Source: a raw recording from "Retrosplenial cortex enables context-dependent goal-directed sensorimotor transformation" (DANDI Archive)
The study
Thirsty head-fixed mice can lick for water within 1 s of a 3 ms single-whisker deflection, but only during one of two background noises, which alternate every 20 trials; licking after a 10 ms tone is always rewarded. The authors ask how context changes the flow of cortical activity from sensation to movement.

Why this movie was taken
It is one of many awake sessions, a control for the calcium-indicator recordings. The marker is tdTomato (line inferred; the file says jRGECO1a), which does not sense calcium: brightness changes reflect blood, movement or stray light. One panel shows left dorsal cortex through the cleared skull; anterior right, lateral up, midline along the bottom; the top right corner is outside the brain. Pixels 27.8 µm; single cells are not resolved. Clip 0 to 29.85 s, 200 frames, each averaging 15 raw frames (0.15 s at 100 Hz), lightly smoothed. Grey is dF/F minus each pixel's 25th percentile in the clip, -3.2% (black) to +5.4% (white), without haemodynamic, motion or bleaching correction here. Pink noise, whisker not rewarded: whisker deflection 2.9 s (first lick ~3.5 s, no water) and 13.4 s (no lick response); tone 23.0 s (first lick ~23.5 s, water). Other movements are not listed.

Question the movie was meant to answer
Without a calcium sensor, does the signal change around stimuli or licks, and if so where and when?

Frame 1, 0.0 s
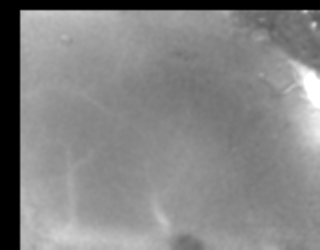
In this thirsty mouse, deflecting one whisker normally excites the contralateral whisker barrel cortex (wS1) through brainstem and thalamus. Activity can then spread to secondary somatosensory and frontal motor areas, and licking recruits the tongue and jaw motor cortex. Here the neurons carry tdTomato, whose fluorescence does not follow calcium, so spiking cannot brighten it directly. Haemoglobin can still change it by absorbing light: in other cortical imaging, active tissue draws in more blood about a second or more later and its fluorescence dims. The clip tests whether whisker, tone and lick events leave such a signature, or a movement artefact.

At 0 s, 2.9 s before the first deflection, most of the cortex sits evenly and modestly above its low baseline, with no patch confined to the sensory areas. Branching vessels stand out posteriorly and near the midline, probably because they hold slightly less blood than later or have shifted slightly. The strongest signal saturates at the anterolateral edge, beside a thin vessel with paired light and dark borders. That pairing suggests displacement, so brain or facial movement, or stray light, is likelier there than local blood flow. A single frame cannot separate these.

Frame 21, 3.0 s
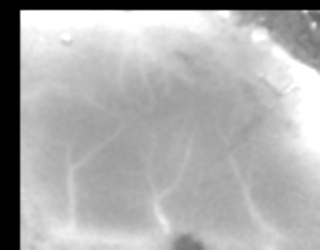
The cortex brightened before the whisker moved, so this change cannot be a response to the deflection at 2.9 s. After a slight dip to 0.9 s, the anterolateral edge saturates by 1.2 s and the lateral edge follows. A thin dark border replaces the anterolateral glow at 2.5 s, and the glow returns by 2.9 s, reversals too fast for local blood flow. An unlisted movement of the face or brain, or stray light, explains them better, though no lick is logged yet.

A slower change accompanies it: the cortex brightens by more than 1% of baseline, and branching vessels running toward the midline, probably veins, strengthen from 1.5 s and stay prominent. Haemoglobin in them is probably absorbing less light, through lower blood volume or higher oxygenation, perhaps linked to movement or arousal; slight displacement could contribute. In other awake mice, large veins draining to the midline sinus lose haemoglobin early in a run, before cortical blood volume rises (PMC11931294). The vessels are now brighter than at 0 s, which contradicts the earlier suggestion that they held less blood then than later. Just after deflection, wS1 shows no distinct patch.

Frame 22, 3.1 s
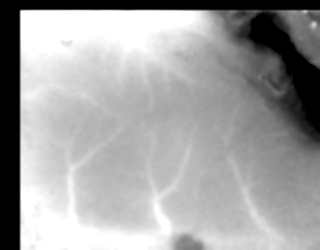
The mouse is probably moving, about a quarter second after the deflection and before the first logged lick at ~3.5 s. Within one frame the anterolateral edge swings from above the top of the scale to below its bottom, more than 8% of baseline, while the posterior lateral and posteromedial borders brighten. Blood flow cannot reverse this fast, and tdTomato cannot report spikes. The curved line at the anterior edge swaps its light and dark borders, pointing to slight displacement. A shifting brain, or face movement changing stray light, would explain opposite signs at opposite borders.

The whisker stimulus may have triggered this, as a whisk or preparation to lick, but the same edge also reversed before it. The central cortex brightens by only about 0.5% and the medial veins sharpen, continuing the earlier trend. wS1 still shows no distinct patch; any blood response to the deflection would be expected later.

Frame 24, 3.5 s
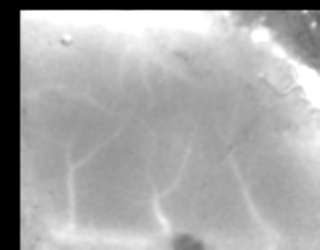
The mouse probably changes its movement as it begins to lick. The brain or face holds nearly the same state from 3.1 to 3.3 s. Within the next frame, which coincides with the first logged lick at ~3.5 s, the anterolateral edge flips from dark to saturated bright while the posterior and posteromedial borders dim. The thin anterolateral line reverses its borders and regains the form it had at 3.0 s, so tissue displacement, perhaps with changed stray light, explains this better than blood.

The central cortex dims by about 0.6% and the medial veins weaken in the same step. Such speed suggests that part of the earlier vein brightening was also movement or light, which weakens its reading as lower blood volume or higher oxygenation.

Neither wS1 nor the frontal cortex shows a distinct patch. However, the bright edge lies toward the tongue and jaw motor cortex, so in a calcium recording such an artefact could pass for lick-related activity.

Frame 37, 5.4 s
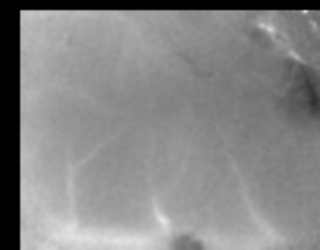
The mouse is probably in a lick bout or related face movement that builds after the first lick and subsides by about 5 s, though later licks are not listed. The anterolateral and lateral borders spread into a broad saturated rim by 3.8 s, which stays broad to 4.2 s and then shrinks. The lateral rim collapses between 4.8 and 5.1 s, and the anterolateral edge turns dark by 5.4 s. Blood flow rarely acts this abruptly, so movement or stray light remains the better explanation.

The central cortex brightens by about 0.7% with the rim, then dims broadly by 5.4 s, and the finer vein branches fade. This comes about 2.5 s after the deflection, late enough for inflowing blood to contribute. However, it is not centred on wS1 or tongue and jaw motor cortex, and it accompanies the rim's collapse. Stray light could also explain bright veins, because added light is a larger fraction of their probably low baseline fluorescence. A residual vein signal outlasts the lateral rim, so a slower blood component remains possible.

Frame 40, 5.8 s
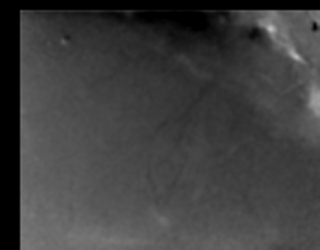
Blood is now the better candidate for part of the signal: the whole visible cortex dims over about 0.4 s, by roughly 2.5% of baseline, while the medial veins fade with it. By 5.8 s a branching tree entering from the lateral side emerges as thin dark lines, as dilating arteries holding more haemoglobin would. The central vein loop below it, faintly bright before, is now slightly darker than the surrounding tissue. This falls about 2.5 to 3 s after the deflection and 2 s after the first lick, but it is not centred on wS1 or tongue and jaw motor cortex. A brain-wide vascular response to arousal or movement is therefore likelier than local neurovascular coupling. The area outside the brain also dims, by about 1%, so falling stray light, or defocus, probably adds to it.

Movement continues alongside. The anterolateral edge darkens further, then flips bright between 5.7 and 5.8 s as the lateral border turns black, and the posterolateral spot regains paired borders. The central dimming continues through this flip, so it is less tied to the edge artefact than the last note suggested.

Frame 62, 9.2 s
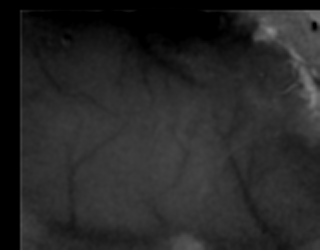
The cortex is probably flushed with blood through its arteries. The branching tree entering from the lateral side turns sharply dark between 6.0 and 6.8 s, and a second dark tree shows posterolaterally by 6.3 s, while the central medial vein is bright again. Opposite signs in neighbouring vessels suit dilated arteries holding more haemoglobin and better-oxygenated or less filled veins. The tissue dims with them, by about 5% of baseline or more, until most of it reaches the bottom of the scale by 6.9 s, about 4 s after the deflection and 3.4 s after the first lick. The area outside the brain dims too, by about 2%, so falling light probably contributes, but it cannot draw the vessels.

The end is abrupt: between 7.0 and 7.2 s the cortex recovers by over 1% and the tree all but vanishes, steep for vessel walls, so displacement or light may add to it. The posterior vein is dark from 6.8 s, whereas the central one brightens again at 7.2 to 7.8 s. By 8.6 s veins and the midline band are dark and stay so, perhaps because they fill after the arteries.

Neither wS1 nor the tongue and jaw motor cortex dims as a distinct patch. The anterolateral edge stays largely dark, then brightens by 9.2 s, suggesting another movement.

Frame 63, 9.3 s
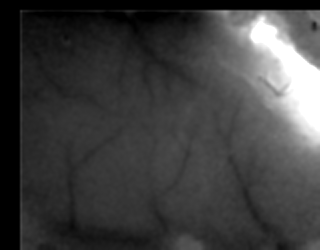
The mouse probably makes another face or body movement, although no stimulus or logged lick falls near this time. Within one frame the anterolateral edge goes from mid-scale or darker to saturated, a rise of several percent that is too fast for blood and cannot be spiking, because tdTomato does not sense calcium. The short bright line beside this edge is replaced by a dark, bent one, so the tissue has probably shifted. The glow fades gradually into frontal cortex, which also fits scattered stray light, but it stops sharply at the brain's outer border.

The central cortex brightens only slightly, and the veins and the band along the midline stay dark. Their persistence supports a separate, slower vascular component, probably haemoglobin still raised after the earlier dimming.

wS1 shows no distinct patch. Because the flare reaches anterolateral cortex without a logged lick, an unlisted movement could mimic frontal activation in a calcium recording.

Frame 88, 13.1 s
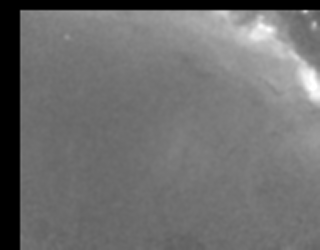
The cortex is probably clearing the extra haemoglobin left by the earlier surge. The central tissue brightens by about 2% of baseline, and the dark veins and midline band fade until almost no vessel stands out by 13.1 s. The recovery is broad rather than centred on wS1 or tongue and jaw motor cortex, which fits the end of a brain-wide vascular response to arousal or movement.

The veins do not clear evenly. Much of their contrast is lost by 9.9 s, but the central vein darkens again from about 10.5 s, is darkest near 11.4 s and fades only by 13.2 s. This second darkening is already visible at 10.8 s, just before the rim flares, and outlasts the flare's steps, so a slow rise in venous haemoglobin fits it better than added light; displacement could still contribute.

The anterolateral flare collapses by 9.9 s, spreads again along the lateral border from 11.0 to 11.8 s, then shrinks, suggesting another unlisted movement. The cortex is thus fairly uniform, but its edge is not fully settled, just before the deflection at 13.4 s.

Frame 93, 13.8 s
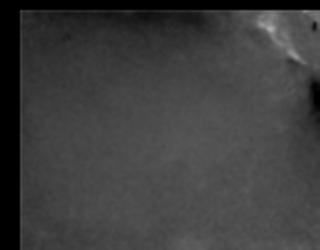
The mouse was probably settling out of its last movement as the whisker was deflected at 13.4 s, and the cortex shows no distinct response in the first 0.4 s. The anterolateral rim was already shrinking by 13.2 s. Its edge then turns from bright to black and the posterolateral spot switches from bright to dark, which fits movement or changing stray light.

The central cortex dims by just over 1% of baseline between 13.2 and 13.8 s, with the lateral border darkening most. The area outside the brain dims by nearly as much, so less light, whether scattered or stray, explains this better than blood. It is also too early for a typical blood response to the whisker, and it is not centred on wS1.

No rim flare like that around the first lick appears in this trial without a lick response. This fits a link to licking or face movement, but earlier flares without logged licks show it is not specific to licking.

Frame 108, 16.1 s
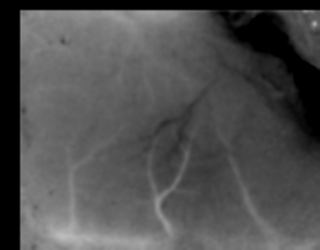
The cortex is probably entering a widespread blood-flow response. From 14.7 s, about 1.3 s after the deflection, veins near the midline brighten. The branching tree entering from the lateral side, the same one that turned dark at 6.0 to 6.8 s, darkens from 14.9 s, and the tissue around it dims by about 1% by 15.9 s. Dilating arteries hold more haemoglobin and absorb more light, whereas the veins draining them may brighten as their blood becomes more oxygenated; the posterior midline band, probably a sinus, brightens too. Stray light would not easily give opposite signs, and the pattern outlasts reversals at the edge, so a vascular component regains support.

The delay could fit a whisker response, but the pattern is not centred on wS1, and similar veins appeared before the first deflection. Arousal or movement is likelier. The anterolateral edge swings from black at 14.1 s to bright by 14.3 s and to broad black by 16.1 s, while paired borders sharpen at 15.3 s, indicating displacement. A flare without a lick response has therefore now appeared, weakening the last note's suggested link to licking.

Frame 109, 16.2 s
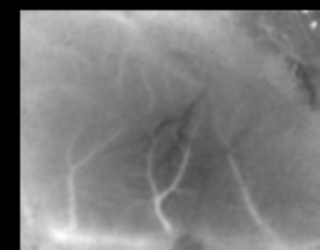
The mouse's brain or face probably shifts back within this single frame, 2.8 s after the deflection and with no lick response. The anterolateral edge rises from below the scale to near its middle, about 4% of baseline, leaving only a thin dark strip. Neither blood nor tdTomato would change this fast. Lateral and anterior cortex brighten with it, more weakly toward the centre, as movement or stray light spreading inward would produce.

The vessels largely keep their pattern through this jump: the medial veins and posterior midline band stay bright, and the central part of the dark, probably arterial, tree stays dark. This strengthens the case for a slower vascular component. The tree's lateral end fades as the tissue around it brightens, however, so displacement or light still alters vessel contrast locally. The dark patch at the midline deepens only relative to its surroundings: it follows them at about a third of their amplitude, looking dark when cortex is bright and bright when cortex is dark, so it is probably a spot with little cortical fluorescence rather than a vessel. wS1 shows no distinct patch.

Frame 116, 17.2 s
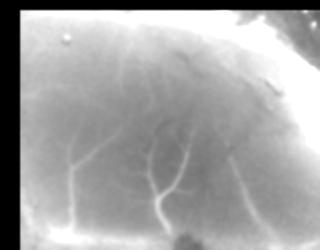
The dilated arteries are probably narrowing again while the veins still drain well-oxygenated blood. The dark, probably arterial, tree loses most of its contrast by 16.5 s and is only a trace by 17.2 s, as the central cortex brightens by about 1% of baseline. The medial veins and posterior midline band stay bright. In other cortical imaging, arteries also recover before veins. However, much of the fading happens within 0.15 to 0.3 s, fast for vessel walls, so displacement or added light probably contributes, and the last note's case for a slow arterial signal is weaker than for the veins.

A separate movement follows. The anterolateral edge brightens from 16.8 s, then between 17.1 and 17.2 s saturates along the whole anterolateral and lateral border, while the thin bright line there gives way to a dark one. No lick or stimulus is logged, so this again looks like face or brain movement or stray light. The centre barely changes with this last jump, and wS1 shows no distinct patch.

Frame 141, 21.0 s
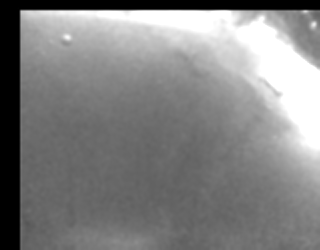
The veins are probably returning to their resting blood oxygenation and volume as the widespread flow response ends. The posterior and anterior medial veins fade almost completely by 18.5 s, while the central one lingers until about 19.8 s; the posterior midline band, probably a sinus, fades too. Central cortex dims by about 1% of baseline, mostly by 18.3 s, then stays nearly flat. By 21.0 s the posterior vein is very slightly darker than the tissue around it.

The anterolateral edge stays saturated in the frames shown and its dark line persists, so the veins fade without a matching edge reversal. The lateral border even brightens slightly from 18.5 s while the veins continue to fade. This gives better support for a separate vascular signal, although declining stray light could still contribute to the earlier part.

wS1 shows no distinct patch. The centre is quiet before the tone at 23.0 s, but the edge remains elevated.

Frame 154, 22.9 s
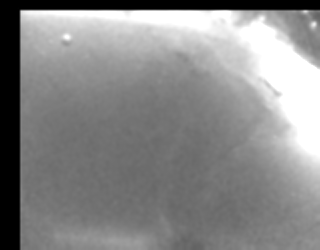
The cortex probably undergoes another brief, widespread change, and it happens before the tone at 23.0 s, so no logged stimulus or lick evokes it. The anterolateral rim widens by 21.2 to 21.3 s and nearly swallows its dark line, suggesting movement or stray light. While the rim holds its width, the central medial vein emerges by 21.6 s, the anterior and posterior ones become clear by 21.9 s, and all peak near 22.2 s. That gradual rise after the rim's step fits blood following movement or arousal: veins holding less, or better oxygenated, haemoglobin.

However, cortex, frontal border and veins peak together and then fall together, and the rim shrinks from 22.4 s with them. The veins largely fade within 0.6 s, fast for oxygenation. Shared light, a brief fall in venous volume from breathing or body effort, or a focus shift could therefore contribute, and the signal is not clearly vascular.

Central cortex brightens by about 1% of baseline, then mostly dims again by 22.9 s, without a wS1 patch. The last note's quiet pre-tone centre did not last.

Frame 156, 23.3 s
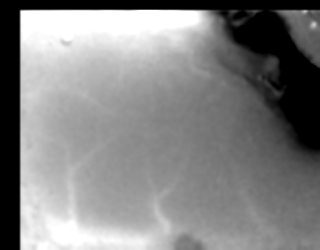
The mouse probably starts moving in response to the tone, before its first logged lick at ~23.5 s. The anterolateral rim loses its glow by 23.1 s and turns black by 23.3 s, while the lateral, posterior and posteromedial borders brighten, many to saturation. The anterolateral line reverses its light and dark sides, so the tissue has probably shifted. The same opposition of borders, and nearly the same line pattern, appeared at 3.1 s, also just before a lick. Jaw opening, whisking or bracing for the lick could produce both, although the edge also reverses without licks.

The central cortex brightens by about 1% of baseline, and the medial veins sharpen, mostly within one frame. That is too fast for a typical blood-oxygenation response, so displacement, focus, added light or a quick fall in venous volume is likelier. Vein contrast alone is therefore not proof of a slow blood signal.

Without a calcium sensor, this widespread change could still pass for activity between tone and lick.

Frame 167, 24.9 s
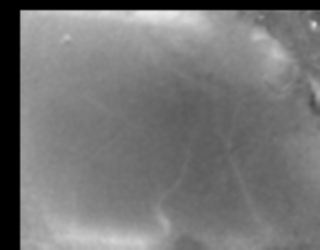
The mouse probably holds a shifted posture while licking and perhaps drinking, then releases it abruptly. The anterolateral edge stays black from 23.3 to 24.6 s, through the first lick at ~23.5 s, then returns to mid-scale or brighter by 24.9 s as the posteromedial border dims. At the first lick after the whisker deflection this edge flipped bright instead, so the artefact follows posture rather than licking in a fixed way.

The medial veins keep brightening until 24.0 to 24.3 s, and the anterior one becomes clear by 23.9 s, although the posterolateral rim is already shrinking. The lateral, probably arterial, tree darkens faintly from 23.9 s, about half as strongly as at 6.3 and 16.1 s. Added light alone fits these opposite signs poorly; dilating arteries, and venous blood that is better oxygenated or squeezed out by the shifted brain, could contribute. The posterior vein weakens by 24.6 s, but most fading accompanies the release, so displacement or focus also matters.

Central cortex dims by about 1% of baseline by 24.9 s. Incoming blood could begin to contribute, but neither wS1 nor the tongue and jaw motor cortex shows a distinct patch.

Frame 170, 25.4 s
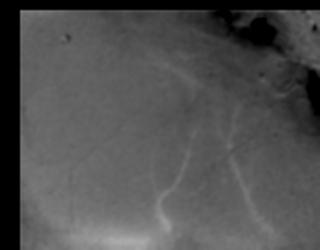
The cortex is probably in a widespread vascular response, about 2.4 s after the tone and 1.9 s after the first lick. The central and anterior medial veins brighten stepwise, and a lateral vein and a finer medial branch emerge. The posterior medial vein does the opposite: bright until 24.6 s, it becomes a thin dark line by 25.2 s. Central cortex dims by almost 1% to its lowest since 16 s at 25.2 s, as added haemoglobin would produce. The delay suits licking, reward or arousal, but no patch marks the tongue and jaw motor cortex or wS1. Veins of opposite sign argue against one uniform change in light; draining territories may differ in blood volume or oxygenation, or slight displacement may reverse the posterior one.

Movement runs alongside. The anterolateral edge saturates by 25.1 s, then turns black between 25.2 and 25.4 s, as the area outside the brain dims and the curved line beside it changes from dark to bright. The posterior and lateral borders dim mainly by 25.2 s. A dark line crossing the anterior vein appears as well; it showed paired borders at 15.3 s, so displacement explains it better than an artery. The central and anterior veins strengthen through both changes, so added light cannot explain them, although focus or displacement may sharpen them.

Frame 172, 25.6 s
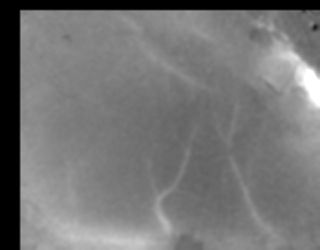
The mouse's face or brain probably shifts back within one frame, while the vascular response continues beneath. By 25.5 s the anterolateral edge jumps from black to saturated, the area outside the brain brightens slightly, and the curved bright line beside the edge gives way to a dark one. Blood cannot do this in 0.15 s, and tdTomato cannot report spikes. The central cortex brightens by about 0.6% of baseline, mostly in the same step, as spreading light or a focus change would produce.

The central and anterior medial veins keep or slightly gain brightness relative to the tissue through the jump, and the lateral vein extends further posteriorly by 25.6 s, which suits better-oxygenated or less filled veins. The posterior vein, dark at 25.2 to 25.4 s, returns as a faint bright line. A sign change within 0.3 s is hard to reconcile with oxygenation, so displacement, focus or a quick change in venous volume is likelier there. The line crossing the anterior vein also weakens with the shift.

Neither wS1 nor the tongue and jaw motor cortex shows a distinct patch.

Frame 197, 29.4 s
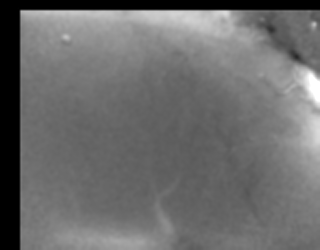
The widespread vascular response is probably ending, about 6 s after the first lick, but it does not decline smoothly. The lateral vein is gone by 26.9 s, when the anterior medial vein is faint. At 27.3 s the central vein reaches its strongest contrast since the tone, and the anterior and posterior ones return until 28.2 s. By 28.8 s all have faded except the central one, which shrinks to a weak stub near the midline. A faint dark line appears where the anterior vein was bright, perhaps from more or less oxygenated blood, or slight displacement.

Central cortex brightens by about 1% in one frame at 27.3 s, dims again by 27.6 s, rises once more to 28.2 s, then falls close to its low baseline. The central vein stays bright through the 27.6 s dip, so vein and tissue separate there, as a vascular signal in the vein would allow.

Another movement interrupts this. The anterolateral edge goes from dark at 26.3 s to a broad saturated rim at 26.9 s that mostly shrinks by 27.6 s, with no stimulus or logged first lick nearby. The rim is still broad during the 27.3 s jump and does not grow with it.

Neither wS1 nor the tongue and jaw motor cortex shows a distinct patch.

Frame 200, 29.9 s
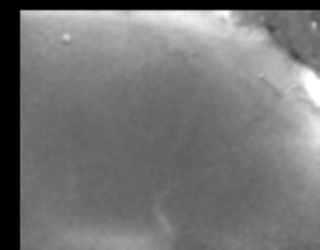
The veins are probably finishing their return to rest while a mild movement, or a little more stray light, brightens the cortex's edge. The central medial vein and the posterior midline band weaken over 0.45 s as the anterolateral and lateral border glows slightly more. Added light alone would not be expected to dim them, although it could reduce their contrast. The faint dark line left by the anterior vein fades gradually too and is largely gone by 29.7 s, without a jump that would mark displacement, so its cause stays open.

Over the clip, cortex without a calcium sensor changed by several percent, most strongly at the edge, around licks but also without any logged event. Broader dimming and vein changes came and went over seconds, probably partly from blood. No distinct patch appeared in wS1, so uncorrected lick-related signals, especially near anterolateral cortex, need this control; one clip cannot establish timing.

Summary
Whisker input normally excites wS1, and licking recruits tongue and jaw motor cortex. Here tdTomato cannot report that spiking, so the movie shows only what blood, movement and light add. The fastest changes sit at the anterolateral edge, which repeatedly reversed within 0.15 to 0.3 s (2.5 to 3.5, 9.3, 14.1 to 17.2, 23.3 and 25.4 to 25.5 s). A thin line that swaps its borders and opposite signs at other borders suggest brain or face movement, with changing stray light.

Slower changes spanned the cortex. It dimmed by about 5% from 5.2 s to a minimum near 6.9 s, about 3.4 s after the first lick, as a lateral, probably arterial, tree turned dark; it recovered towards 13.1 s. The tree darkened again at 14.9 to 16.5 s and faintly from 23.9 s. Medial veins were bright around 1.5 to 5.4, 14.7 to 19.8, 21.6 to 22.9 and 23.3 to 28.8 s. Blood volume and oxygenation, driven by movement or arousal, probably contribute. However, many vein changes had abrupt steps, and areas outside the brain dimmed with the cortex, by about 2% at 6.9 s, so displacement, focus and light also matter. At 29.9 s veins were near rest while the edge stayed bright.

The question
Yes, the signal changes without a calcium sensor, so the movie partly answers the question. Around the first licks (~3.5 and ~23.5 s) the edge swung by several percent, already at 3.1 and 23.3 s, after the stimulus and before the lick. Widespread dimming followed at 5.4 to 6.9 s. After the tone, vein contrast peaked at 24.0 to 24.3 s, and the central vein again at 27.3 to 27.6 s. The 13.4 s deflection brought no distinct early response; the edge changed from 14.3 s and the veins from 14.7 s. No distinct patch appeared in wS1 or tongue and jaw motor cortex: within a second of each stimulus wS1 stayed within about 0.1% of its surroundings, whereas the same comparison rose by half a percent or more after whisker deflections in a calcium-indicator recording of another mouse. Similar widespread changes occurred without logged events (1.5 to 2.5, 9.3, 21.3 to 22.4 s), so three trials without movement records cannot establish timing or cause.

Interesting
1. The lateral tree darkened while the central vein beside it was bright (6.3, 16.1 and, faintly, 24.3 s). The two do not overlap, so they are probably separate vessels: arteries gaining haemoglobin and a vein losing it or carrying more oxygen. In running mice, large draining veins lose haemoglobin before arteries fill (PMC11931294). Opposite signs: confident; cause: moderate to low, because the vein also flipped sign within 0.3 s around 5.8 to 6.2 s. Test: two-wavelength reflectance imaging with angiography.

2. At 3.1 and 23.3 s the anterolateral edge darkened while posterior borders brightened, before licks to different stimuli. Another recording of this mouse did the same between a tone and its lick. This may reflect a shared preparatory movement. Confidence is modest: three cases, and the edge also reverses without licks. Test: align face video and brain displacement to many licked and unlicked trials.

3. Deep cortical dimming followed the unrewarded first lick (6.9 s) but only a shallow dip, at 25.2 s, followed the rewarded one. Reward does not explain this simply, because in the other recording of this mouse the cortex fell by over 2% within a second of a rewarded first lick. Effort, posture or arousal may set the depth; confidence is low. Test: compare many trials with pupil, breathing and haemoglobin measurements.

